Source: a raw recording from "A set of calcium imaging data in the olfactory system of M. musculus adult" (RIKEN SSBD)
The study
In vivo two-photon GCaMP imaging (Olympus FV1000) at several levels of the adult mouse olfactory system, comparing activity during nasal airflow (natural breathing, artificial sniffing or continuous flow) and during odors at several dilutions.

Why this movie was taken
It is one odor trial of many, filmed as a narrow strip scanned fast enough to follow single sniff cycles. The mouse is alive and tracheotomized; GCaMP3 (brighter when calcium rises) is in olfactory bulb mitral/tufted cells, probably their dendrites in glomeruli (inferred). Odor: octylamine 1:100 (inferred from the file label) for 12 s. Onset is not recorded; about 55 s is inferred. Artificial sniffing, one cycle per 0.6 s (inferred); no breathing trace. Both panels show the same 378 x 24 µm strip, 0.66 µm per pixel. Top: fluorescence, lightly smoothed. Bottom: dF/F against the mean of 48-53 s, 4 µm blur: black no change, red +30%, yellow +80%, white +150% or more, blue -25%, cyan -50%. 286 frames, 0.098 s apart, each the mean of 3 scans, covering 48.0-75.8 s of an 81 s recording. Detector offset is not subtracted; there is no motion or bleaching correction.

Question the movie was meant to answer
Does calcium in the strip change around the odor period, and if so where, when and in which direction, and is there any modulation at the sniff rhythm?

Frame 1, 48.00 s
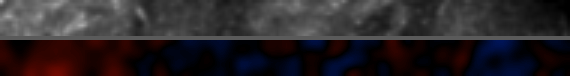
The strip crosses the olfactory bulb of a living mouse, probably at the level of the glomeruli, where each cluster of olfactory sensory axons sharing one receptor type meets the apical dendritic tufts of its own mitral and tufted cells. Sensory axons release glutamate onto these tufts, and depolarization and spikes let calcium in, which GCaMP3 reports with a lag of a few hundred milliseconds. Periglomerular and other local interneurons can suppress the same tufts, so an odor may raise or lower calcium. Airflow alone can also drive sensory neurons, some of which are known to be mechanosensitive, so 0.6 s artificial sniffs could impose a rhythm even before octylamine arrives.

The tissue is in its pre-odor state. Three patches of textured neuropil, roughly 60 to 110 µm across and separated by darker gaps, are the right size to be glomeruli; the gaps may hold vessels or cell bodies with little indicator. The brightest patch, at one end, sits modestly above its own baseline mean, while the rest is a weak mosaic of small rises and dips, much of it probably noise. The coherent rise in that end patch could be spontaneous or sniff-driven dendritic activity, or slight tissue movement; one frame cannot tell.

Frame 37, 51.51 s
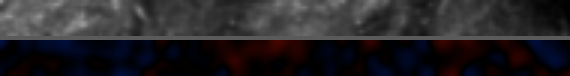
The glomeruli are not silent before the odor: the middle and third patches already pulse at the sniff rhythm. Their tufts rise and fall together by only a few percent, with shared peaks near 48.3, 48.9 and 49.5 s and again at 51.3 s. The largest reaches about +10% in the middle patch at 50.73 s. The end patch and the dark gap show almost none of this, so it is not a brightness change along the strip, and probably not tissue pulsation.

Each artificial inhalation therefore probably drives a small glutamate volley before octylamine arrives. Mechanosensitive sensory axons could supply it, as respiration-locked bulb activity is attributed mainly to their pressure sensitivity (PMC8007577); traces of odor in the air could do the same. The end patch's rise at 48.00 s fades within about 0.3 s and does not become a sustained response.

From 50.24 to 50.44 s the tissue shifts by about 2 µm and returns: rises and dips pair up along the dark gap beside the middle patch. This is movement rather than calcium, perhaps from the mouse's own breathing, which the tracheotomy separates from the artificial sniffs.

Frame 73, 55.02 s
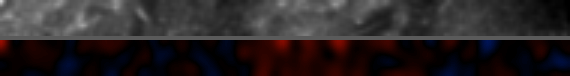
The same two glomeruli keep their faint sniff-locked pulse, and no odor response has yet clearly started. The middle patch peaks weakly near 52.0, 52.5, 53.1, 53.7, 54.3 and 54.9 s, and dips between these to as little as -8% at 52.88 s and -7% at 54.63 s. The third patch follows nearly in step. No sideways tissue movement accompanies these cycles, and the end patch stays flat, so airflow-driven input to selected glomeruli is a better explanation than noise or tissue pulsation. A small focus movement cannot be fully excluded.

The middle patch's rise just before 55.02 s belongs to this series. It begins at 54.83 s, reaches about +8% at 54.93 s and is already weaker, near +5%, at 55.02 s. That comes one sniff after the previous peak and is no larger than the airflow-linked peak at 50.73 s. It is therefore probably another inhalation of nearly odor-free air, although the first trace of octylamine could be mixed in. The dips are troughs of the pulse and give no clear evidence of local inhibition.

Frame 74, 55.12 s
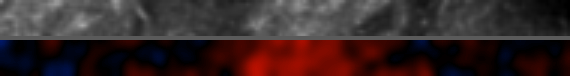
The middle glomerulus now seems to be activated as a unit: within about 0.1 s its rise goes from roughly +5% to +14-20% across some 70 µm of neuropil. Its neighbours stay near baseline, so the signal is local rather than a brightness change along the strip.

A rise this fast and shared suggests that many mitral/tufted tufts were depolarized together, probably by a synchronized volley of glutamate from their common sensory axons, reinforced by the electrical and glutamatergic coupling known between tufts of one glomerulus. The weak flanks may be out-of-focus dendrites or image blur.

The rise now exceeds every airflow-linked peak seen so far, and it comes while the last small pulse should be subsiding. It has no matching dips along its borders, which argues against sideways movement, though a focus shift remains possible. This makes it the probable first moment of the octylamine response; persistence over the next sniffs would help decide.

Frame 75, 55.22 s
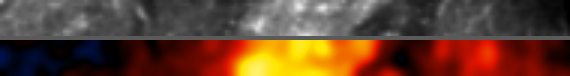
The middle glomerulus is now strongly activated: in about 0.1 s its mitral/tufted tufts go from roughly +14-20% to +57-88% across some 90 µm of neuropil, and their raw fluorescence brightens visibly. A rise this large, filling the patch and stopping sharply at the dark gap beside it, makes a calcium response far more likely than noise or a focus shift.

Beyond that gap, the third patch now joins, at about +20% on average and up to +40% in places. Its weaker rise, about one frame later, probably means sparser or less sensitive receptor input, though a small signal also takes longer to clear the noise. The end patch stays near or slightly below baseline, no more than its usual flicker, so it gives no clear sign of inhibition.

This selectivity fits octylamine engaging some receptor types and not others, as known for glomerular odor maps. The rise is several times larger than any pulse that airflow alone produced, so odor-driven input is the likelier cause.

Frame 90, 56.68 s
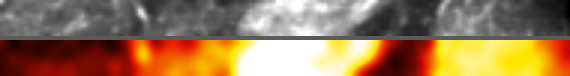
The octylamine response now looks established and sniff-locked. The middle glomerulus passes +150% over much of its width by 55.41 s, and the third patch reaches about +75% at the same moment, its rise lagging by less than 0.1 s. Both then peak together near 55.5, 56.0 and 56.6 s and dip at 55.7 and 56.3-56.4 s. The third patch swings between about +70% and +100%; the display ceiling hides the middle patch's highest values. Each inhalation probably renews the glutamate volley before calcium and slow GCaMP3 unbinding can return to baseline, leaving a ripple on a plateau.

The pulse that airflow alone produced was small; with odor it grows severalfold. Its peaks also come about 0.1 s earlier than the pre-odor rhythm predicts, as if octylamine advances the time in the sniff at which these tufts are driven. Without a breathing trace, the sniff clock is inferred.

The dim zone beside the middle patch also rises, to about +50-60% on average, along with a thin process bordering the end patch; responsive dendrites lie there, perhaps of another glomerulus. The end patch leaves baseline by about 55.6 s and creeps up to +10-15%. The dark gap beside the third patch changes little, arguing against a general brightness shift.

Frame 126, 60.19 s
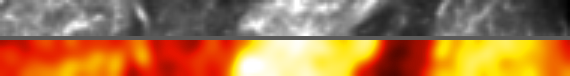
The odor response is now diverging between glomeruli. The end patch climbs steadily from about +15% at 56.68 s to roughly +47%, highest (about +60%) around an oblique bundle of dendrites that also brightens in raw fluorescence. Meanwhile the middle patch's mean falls from about +137% to +104%, and the dim zone beside it from about +50% to +30%. The third patch also eases, from about +86% to +68%.

The end patch's rise is probably its own. Its neighbours are falling, its texture stays in place, and its small ripple peaks about 0.2 s after the middle patch's, which light spilling from that patch would not do. Its sensory axons may be less sensitive, recruited as octylamine accumulates; with stronger odor, glutamate signals are known to adapt in strongly driven glomeruli and to grow slowly in weakly driven ones (PMC8059884). Early inhibition that lifts could also delay it. The declines probably reflect receptor adaptation and growing inhibition, including GABA acting on axon terminals.

The sniff ripple continues every cycle: by 60 s the middle patch swings between about +84% and +123%, and the third between +54% and +84%, nearly in step.

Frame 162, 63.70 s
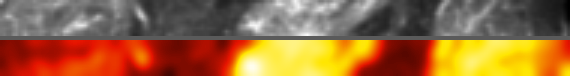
The glomeruli stay active, but their slow trends now run in different directions while octylamine is presumably still flowing. The end patch's rise proves transient: it peaks near +48% at about 60.4 s and sinks to about +32%, the oblique dendrite bundle staying highest. The middle patch's mean eases only from about +104% to +88%, and the dim zone falls from about +30% to +19%. The third patch reaches its lowest mean, about +65%, near 60.5-61.5 s and then recovers to about +78%.

Steady odor accumulation cannot by itself explain an end patch that now falls, so desensitizing receptors, synaptic depression or growing periglomerular inhibition probably overtake it. The third patch's recovery argues against uniform bleaching; its input may be facilitating, or an early inhibition may be easing.

The sniff ripple stays regular at about 0.6 s per cycle and almost in phase in the two patches. The middle patch swings between about +70% and +107%, and the third from +50-80% early to +62-92% late. Its depth barely changes as the middle patch's mean falls, so each inhalation still delivers a similar pulse on a shrinking tonic level.

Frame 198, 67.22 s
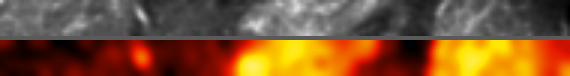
The end glomerulus fades while its neighbours keep responding. Its mean falls gradually from about +32% to +14% by 66.05 s and +8-10% by 67.22 s, so it is small but not yet at baseline. The oblique dendrite bundle starts highest, at about +40% until 64.5 s, and falls alongside, to about +14%. The decline was already under way well before the inferred odor end near 67 s, so weakening sensory drive or growing local inhibition is more likely than odor removal, though the valve time is uncertain. There is no undershoot.

The thin process beside this patch stays near +40%, so it probably follows a different input, perhaps as a dendrite of another glomerulus.

The middle patch's mean declines slowly from about +88% to +79%, while the third holds at about +78-83%. Both still pulse with every sniff, the middle between about +62-70% and +97-108%, the third between +62-70% and +93-97%. Their low values at 67.22 s come close to the trough of a cycle, not from a loss of response. Continued adaptation of the middle patch explains its slow decline; the third's drive appears well sustained.

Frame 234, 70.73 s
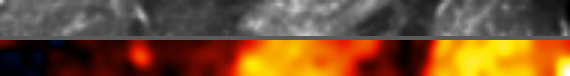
The sniff pulse now collapses in the third glomerulus, although its calcium stays high. Its swing shrinks from about 30 points before 67.2 s to some 12 by 68.6-69.0 s and about 5 by 69.6 s. Peaks fall and troughs rise, so the mean stays near +76-78%. In the middle patch the pulse persists but shrinks, from roughly +58-94% at 68 s to +57-77%, and the mean eases from about +79% to +69%.

This change comes about 12-13 s after the response began, near the inferred odor end, and is probably the effect of octylamine no longer arriving with each inhalation. The middle patch's continuing pulse suggests that airflow has not stopped. There is no fast decay to baseline, and GCaMP3 decay alone is too quick to hold such a plateau, so calcium is probably still being replenished by a drive that no longer follows the sniffs in the third patch. Octylamine lingering in mucus or tubing, or persistent mitral/tufted firing, could supply it; slow returns after odor offset are known for glutamate input to these tufts (PMC8059884).

The end patch drifts from about +8% to +3-5%. A thin process beyond the third patch climbs to about +100%, but it lies at the strip's border in very dim tissue, so slow drift could bring it into view.

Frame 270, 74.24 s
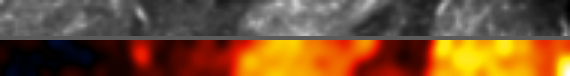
The middle and third glomeruli hold a nearly steady plateau, now about 7 s after the inferred odor end, but they treat the sniffs differently. The middle patch averages about +70%, easing to +63%, and still pulses every cycle, with peaks near +69-79% and troughs near +56-63%; its dips at 72.48 and 74.14 s belong to this rhythm. The third stays near +73-77% with almost no regular pulse. Airflow therefore probably continues, while the third patch's tufts no longer follow it.

The middle patch's peaks arrive slightly earlier in the expected sniff cycle than during the odor, by some 50-60 ms, so its timing shifts as the response fades.

Such stability suggests that calcium entry into the tufts roughly balances its removal. Octylamine lingering in mucus or tubing could keep sensitive receptors driven; the third patch's flat, nearly undiminished signal would fit a tonic, near-saturated input. Persistent firing remains possible.

The end patch settles within a few percent of baseline, with no sustained suppression or off-response. Its silence and the stable texture make a shared focus change an unlikely cause of the plateau. The thin process beside it has declined to about +30%, still independent of that patch.

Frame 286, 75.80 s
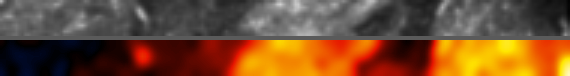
The middle and third glomeruli are still active when the movie ends, nearly 9 s after the inferred odor end, so no return to baseline was captured. Lingering octylamine or self-sustained mitral/tufted firing remain possible, as does incomplete valve closure.

The middle patch's sniff pulse weakens further. It peaks at about +67% at 74.53 s, dips to +57% at 74.73 s, peaks again at +66% near 74.9-75.0 s and then falls to +49% at 75.31 s. It recovers only to about +56%, without a clear further peak. The third patch also drops then, from about +75% to +60%, and regains +68%. This shared fall is larger than the recent ripple. The end patch and dark gap change by only a few percent, so a reduced drive to both responding glomeruli is possible, but a slight focus movement may contribute; the movie ends too soon to show whether it lasts.

The end patch finishes at baseline, within its usual flicker, so there is no sign of inhibition. The thin process beside it still holds a little under +30%.

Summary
In the olfactory bulb, sensory axons sharing one receptor type release glutamate onto mitral/tufted tufts within a glomerulus. Depolarization lets calcium in, which GCaMP3 reports with a lag, while local interneurons can restrain both axon release and tufts.

From 48 to about 55 s the middle and third probable glomeruli pulsed together by about 4-5% at 0.6 s intervals, probably driven by airflow. The odor response began in the middle patch at 55.12 s and passed +150% by 55.41 s; the third followed by less than 0.1 s, reaching about +75-100%. Both then pulsed with every sniff, nearly in step, with swings of about 30-40 points. The end patch left baseline by about 55.6 s, climbed slowly to about +48% at 60.4 s and sank to +14% by 66.05 s and to within a few percent of baseline after 70 s.

The middle glomerulus's mean fell to about +79% at 67.22 s and +55-60% at the end. The third dipped to about +65% near 61 s, recovered to about +80%, and stayed near +75% until a late drop. From about 67.5 s the third's pulse vanished within a few sniffs, while the middle's shrank gradually. Both were still active at 75.80 s. Adaptation and inhibition probably shaped the declines; lingering octylamine or persistent firing could explain the plateau.

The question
The movie answers most of it. Calcium rises in the middle and third patches from 55.12-55.22 s, and slowly and transiently in the end patch. No convincing decrease below baseline occurs. Octylamine is the likely cause, and three other octylamine trials from about the same field repeat the pattern, but valve times are inferred and no blank-air trial was available. Activity outlasts the movie, so the full offset is unresolved; the loss of the third patch's pulse near 67-69 s, seen in all four trials, is the best sign of odor end.

Sniff modulation is clear in the middle and third patches: a 0.60 s rhythm, weak before odor, about five times larger during it. The end patch and dark gap lack the pre-odor rhythm, so a general brightness change does not explain it. Without a breathing trace, its identity as the sniff cycle rests on the matching period.

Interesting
1. Odor enlarges the pulse and advances it: the middle patch's peaks come about 0.1 s earlier than the pre-odor rhythm predicts, in all four trials. Octylamine may shift when in the sniff these tufts fire. The advance is clear, but a large signal on a slow, nonlinear indicator could distort peak times. Test with a recorded airflow trace, a dilution series and glutamate or voltage imaging.

2. After the probable odor end the third glomerulus keeps its mean calcium but loses its pulse, while the middle keeps pulsing, so airflow probably continues. Tonic drive from lingering octylamine, or self-sustained firing, could do this. The difference is clear, the cause unknown. Test by measuring odor at the nostril, by flushing with clean air and stopping the sniff pump, and by imaging axon-terminal calcium.

3. The end patch ramps up and fades while its neighbours continue, and its small ripple lags theirs by about 0.2 s. Low-affinity input overtaken by adaptation, or shifting inhibition, could do this. I am confident of the time course, less so of the mechanism. Stronger and weaker octylamine should shift its ramp if affinity matters; blocking GABA receptors locally would test inhibition.

